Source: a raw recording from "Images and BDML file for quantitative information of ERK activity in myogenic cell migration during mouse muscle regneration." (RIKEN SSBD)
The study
Hindlimb muscle of live mice was injured with cardiotoxin and imaged by two-photon microscopy. At 3 days, mice were imaged before and after injection of DMSO, a MEK inhibitor or a CDK inhibitor; the collection allows cell movement to be compared between these conditions.

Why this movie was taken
It is an untreated baseline, 3 days after injury, of an R26R-EKAREV/Pax7-CreERT2 mouse later given the CDK4/6 inhibitor palbociclib (inferred from file names). No injection occurs within it. Green: EKAREV-NLS in nuclei of Pax7-lineage myogenic cells (satellite cells and progeny); CFP and FRET are summed, so brightness does not report ERK activity. Magenta: tdKeima in non-recombined cells, mainly myofibres. Both may include autofluorescence and bleed-through. Single field, 7 frames at 0, 5, 10, 15, 22, 27 and 32 min, excerpted from a longer session; 0.795 µm per pixel. A new file starts at frame 5, where focus and brightness can step. Each frame projects an 80 µm stack (green maximum, magenta mean). Sideways drift was corrected; depth drift and tissue deformation remain, so nuclei may fade, appear or shift together.

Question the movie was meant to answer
Before any drug, do individual myogenic nuclei change position or shape in regenerating muscle, and if so how?

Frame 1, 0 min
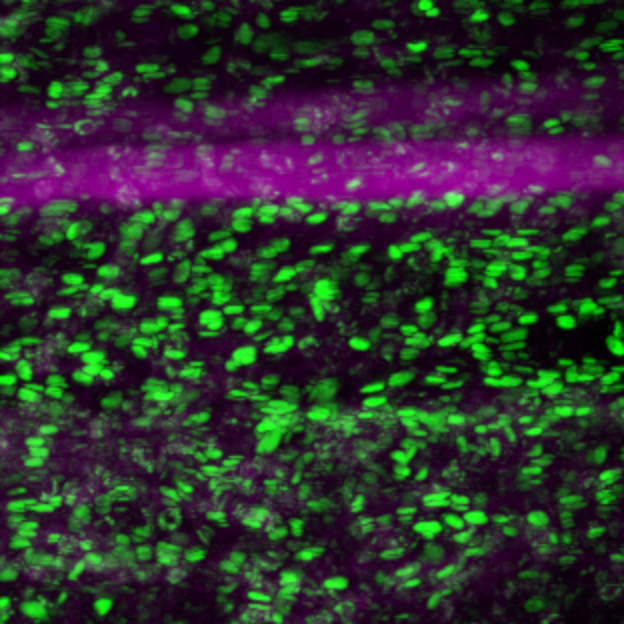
Three days after cardiotoxin, this muscle is in its expansion phase: Pax7-lineage cells have repopulated the injured tissue, but few intact fibres remain around them. Satellite cells normally sit quiescent between a myofibre and its basal lamina. From other work, toxin-killed fibres are cleared by phagocytes, leaving basal lamina tubes in which activated satellite cells divide, migrate as myoblasts, mostly along the tube axis (PMC9745096), and later exit the cycle and fuse into new fibres.

Here hundreds of EKAREV-labelled nuclei crowd the tissue, far more than the sparse satellite cells of resting muscle. Most are ovals about 14 µm long, and over half of the elongated ones lie within 20 degrees of the axis of the strongly tdKeima-positive fibre, probably a survivor. That order suggests the old matrix scaffold still guides the cells, although some nuclei lie obliquely or crosswise. Some side-by-side stacks of thin bands may be one nucleus recorded repeatedly as the tissue moved during the stack, so they are weak evidence for cell number. A fainter tdKeima band beside the bright fibre may be a second survivor at another depth; elsewhere tdKeima is weak, consistent with fibre loss. The hazy, granular patches between nuclei may be autofluorescent debris or phagocytes, and the nucleus-poor gap among the myogenic cells could be a vessel or an unlabelled fibre.

The baseline asks whether individual nuclei travel or change shape before palbociclib blocks CDK4/6, which drives G1 exit. One frame shows alignment, not movement, and summed CFP and FRET cannot reveal ERK activity.

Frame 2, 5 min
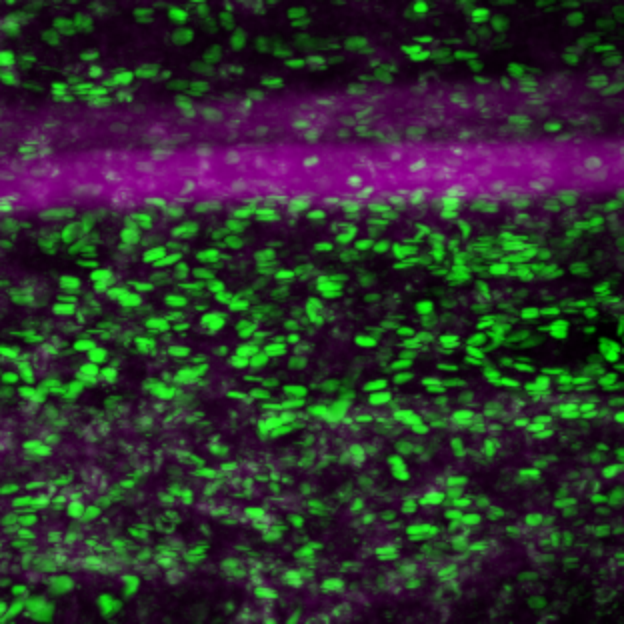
The myogenic population has largely held its arrangement over these five minutes, though a few nuclei have begun to shift along the fibre axis. The isolated mid-field oval and the lower nucleus of the close pair below it slide about 4 to 5 µm one way, while a large bright oval in the lower tissue slides about 7 µm the other way. Each shift is less than a nuclear length, and near the lower oval the tissue and its neighbours also move by up to about 3 µm, so no individual cell can yet be credited with migrating. Five minutes cannot separate slow crawling from strain.

The striking changes come in local groups. Below the surviving fibre, nuclei become hooked, smeared or comb-like together, and several large ones appear together at one lower corner. Neighbours changing in concert argue for tissue movement, perhaps breathing or muscle tone, during the stack, rather than nuclear remodelling.

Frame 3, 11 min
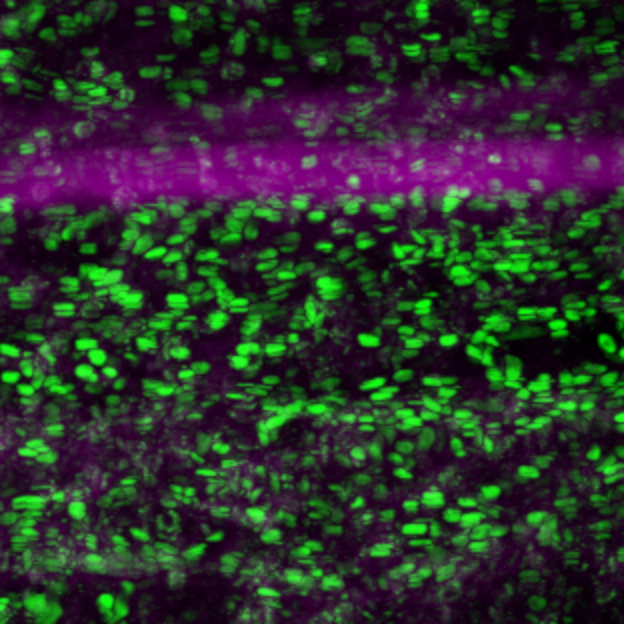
Most myogenic cells still hold their places after about 11 minutes, but a few now stand out against their surroundings. The large bright oval in the lower tissue has slid about 12 µm along the fibre axis since the start, in the same direction over both intervals, while two neighbours within about two nuclear lengths stay nearly fixed. A nucleus just beside those neighbours has begun to slide the opposite way, by about 6 µm in this interval. Movement in opposite directions among stationary neighbours is hard to produce by simple tissue drift, so crawling along the old matrix becomes plausible. The isolated mid-field oval has shifted only slightly more. The close pair below it stays together but is slightly more offset along the fibre axis.

Shape changes run in both directions. The hooked smear left of that pair has gone, a lobed diagonal nucleus below it now appears as one short oval, and a striped nucleus right of the isolated oval has become single, while another above it has become double. New distortion appears beside the nucleus-poor gap. Such reversals within six minutes fit tissue moving during scanning better than nuclear deformation or division. The gap and its border of nuclei persist, suggesting a real anatomical boundary, still unidentified.

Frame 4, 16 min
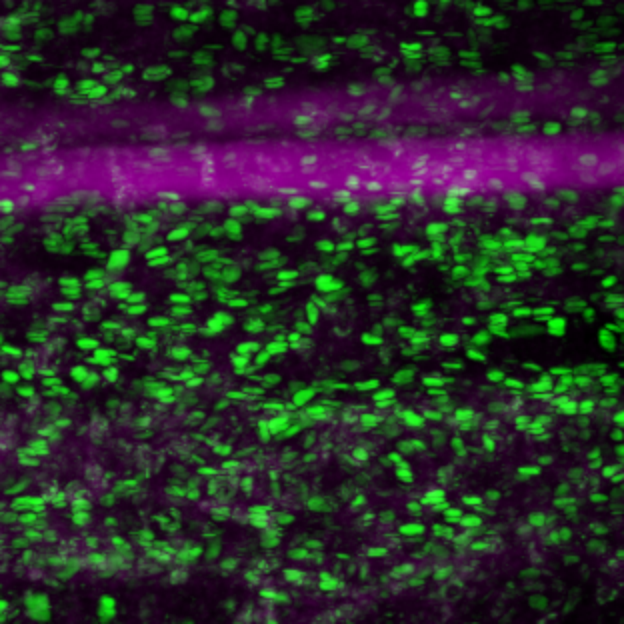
Most myogenic cells stay in place at 16 minutes, but several now look like slow movers. In the close pair below the isolated mid-field oval, the upper nucleus has slid about 4 µm along the fibre axis while its partner barely shifts, and their offset has grown in the same direction over successive intervals. In the lower tissue, the large bright oval has gone a little farther one way and the nearby nucleus about 4 µm farther the other way, with the nuclei between them still fixed. Persistent relative movement in both directions, perhaps crawling along old matrix, is more plausible than before; shear between layers at different depths could still contribute.

Most shape changes still look like passing distortion. The smear at the lower border of the nucleus-poor gap has resolved into separate ovals, while a nucleus at its upper border has become comb-like. Steeply tilted nuclei below the gap keep both position and angle, so some cells really do lie off the fibre axis. The fainter tdKeima band beside the surviving fibre, blurred at 5 and 11 minutes, is again about as distinct as at the start, so it is more likely a second fibre passing in and out of depth than a newly formed one.

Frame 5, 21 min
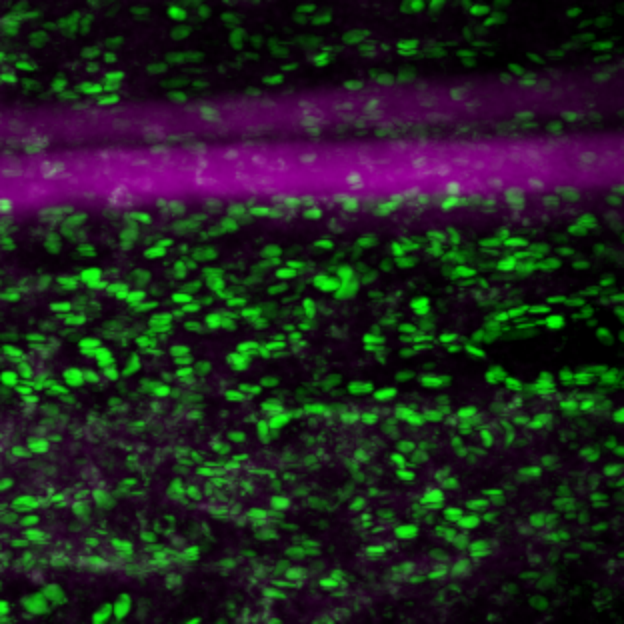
Most myogenic cells still hold their territory, but the candidate movers have gone further. In the close pair below the isolated mid-field oval, the upper nucleus has again slid 5 µm or more along the fibre axis, away from its partner, which hardly moved. In the lower tissue, the large bright oval and the nucleus moving opposite to it each advance another 3 to 4 µm, while the nuclei between them stay put. Displacement that keeps its direction over several intervals suggests slow crawling along residual matrix better than back-and-forth tissue shear does. The upper nucleus of the pair also looks plumper, however, so part of its offset could come from a different depth or distortion.

This interval spans the file change, so widespread fading and appearance of nuclei say little about the cells. The isolated oval now looks doubled, a curved form has appeared beside a bright nucleus above it, and two large nuclear profiles in the lower corner now look paired. None shows a division sequence. The bowed nuclear cluster left of the isolated oval and the steeply tilted nucleus above that cluster keep their arrangement, supporting a largely stable tissue framework.

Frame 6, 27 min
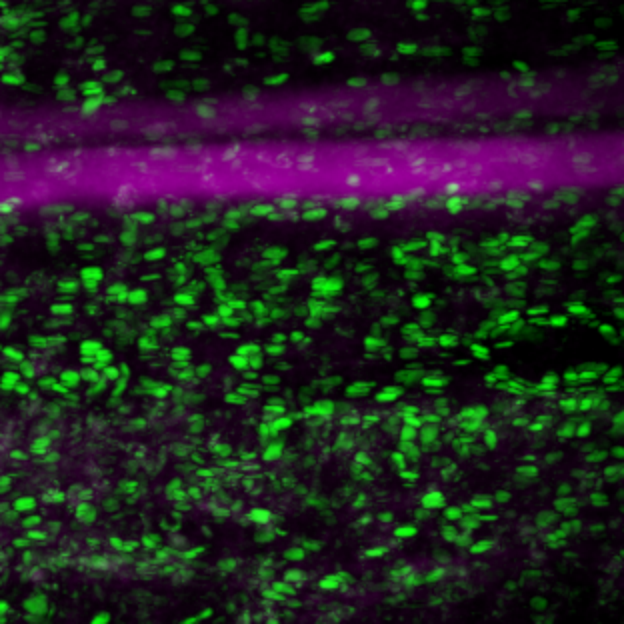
The myogenic cells still keep their neighbourhoods, and most movers have slowed. In the close pair below the isolated mid-field oval, the upper nucleus holds almost the same position, while both nuclei now look layered; its earlier displacement could be slow crawling that has paused. The large bright oval in the lower tissue also hardly advances, but the nucleus moving opposite to it slides about 3 µm farther past neighbours that stay fixed. Cells that pause and move independently of one another fit individual crawling better than a shared tissue strain.

The doublings at 21 minutes mostly reversed: the isolated oval is more nearly single, the curved form above it has gone, and the paired large profiles in the lower corner are reduced to one, now at the field edge. Cells that had divided should leave two lasting daughters, so passing tissue motion or depth shift explains these better. Conversely, several bright nuclei now appear in stacked groups just below the pair, and the steeply tilted nucleus above the bowed cluster is lost in comb-like profiles. Such grouped change again suggests tissue strain. The bowed cluster, the surviving fibre and the nucleus-poor gap persist, so the larger tissue architecture is stable.

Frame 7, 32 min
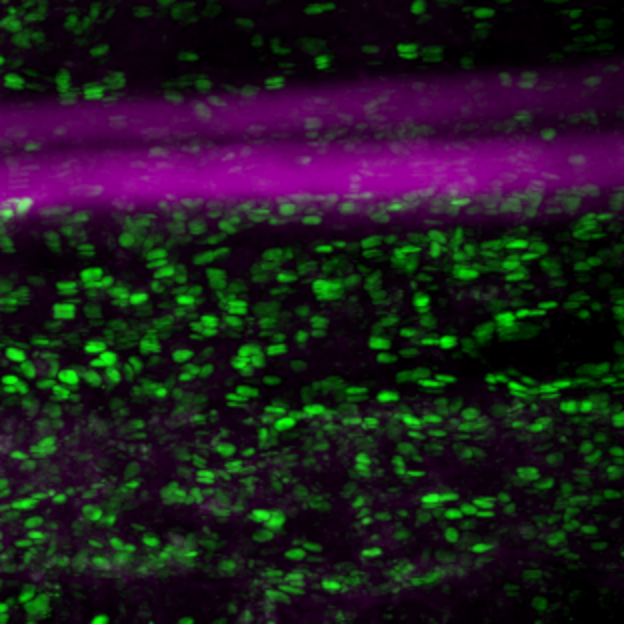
The myogenic cells end the baseline in much the same neighbourhoods, and most movers gain little in this last interval. The upper nucleus of the close pair has faded into two thin bands only slightly farther from its partner, which has sharpened into one oval. The isolated mid-field oval slides about another 4 µm along the fibre axis. EKAREV signal falls by about a quarter while tdKeima holds, so depth drift probably explains much of the fading, including that of the large bright oval in the lower tissue.

The stacked groups below the pair have mostly resolved into separate ovals along the fibre axis, and the comb-like profiles bordering the nucleus-poor gap are now slender and parallel to it. This reversal fits tissue strain during scanning and shows again that the axial order is real. New doublets farther below probably have the same cause, with no visible division sequence. The bowed cluster looks more curled but stays put.

Over 32 minutes, then, most nuclei stay within about half a nuclear length, but a minority slide 10 to 20 µm along the fibre axis, in both directions and past stationary neighbours, which is best explained by slow crawling though shear is not excluded. Nuclear shape changes are mostly reversible distortion; proliferation could continue unseen.

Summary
Three days after cardiotoxin, Pax7-lineage cells crowd the injured tissue. In other studies, satellite-cell progeny divide and migrate mostly along the axis of surviving basal lamina tubes (PMC9745096) before fusing. Here most EKAREV nuclei lie roughly parallel to a surviving tdKeima-positive fibre, consistent with matrix guidance.

From 0 to 32 min the tissue framework held: the fibre, a fainter second tdKeima band beside it, the nucleus-poor gap and the bowed cluster persisted. The second band blurred at 5 to 11 min and cleared again, probably through depth drift. Comb-like, smeared and doubled nuclei came and went in groups, which fits tissue moving during the stack; uninjured muscle in this dataset shows similar passing doublets.

Within that framework a minority of nuclei travelled. About one in six of those that could be followed throughout shifted 10 µm or more along the fibre axis, some each way, and almost none did so across it. In the lower tissue a large bright oval slid about 19 µm by 27 min and a nucleus nearby slid about 18 µm the opposite way by 32 min, while three neighbours stayed within about 4 µm. The isolated mid-field oval shifted about 14 µm, and the close pair below it drew apart by about 20 µm. No division sequence was visible.

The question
Yes for position: before the drug, some nuclei move gradually along the fibre axis, by one nuclear length or a little more in half an hour (about 0.6 to 0.7 µm per minute for the fastest), while most stay in place. Slow crawling is the best explanation, because movers pass stationary neighbours in both directions and keep their direction over several intervals, whereas jitter across the axis reverses. The same measure in one uninjured field found no displacement of this size. Shear between layers at different depths is not excluded, since the stacks are projected, identities were matched by appearance, and the lower oval is too faint to follow confidently at 32 min. Shape change is not established: distortions reversed within one or two intervals, as at 11, 21 and 32 min. The movie gives no drug comparison.

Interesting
1. Nuclei slide in opposite directions along one axis. This probably means myoblasts crawl both ways along matrix tubes; layers shearing at different depths is the alternative. Confidence is high for displacement, moderate for crawling. Tracking nuclei in the unprojected stacks against second-harmonic collagen would separate these.

2. Pale EKAREV nuclei overlie the surviving fibre throughout, and others line its edge. They could be its satellite cells, newly fused myonuclei, or cells above or below it. Their presence in projection is clear, but their location is not. Optical sections, then laminin and dystrophin staining, would show which side of the fibre membrane they occupy.

3. Slender axial nuclei border the nucleus-poor gap, most clearly at 32 min. The gap could be a vessel with myogenic cells beside it, or an unlabelled fibre or empty tube. Its persistence is fairly certain, its identity unknown. Intravenous dextran would reveal a perfused vessel, and laminin staining a tube.

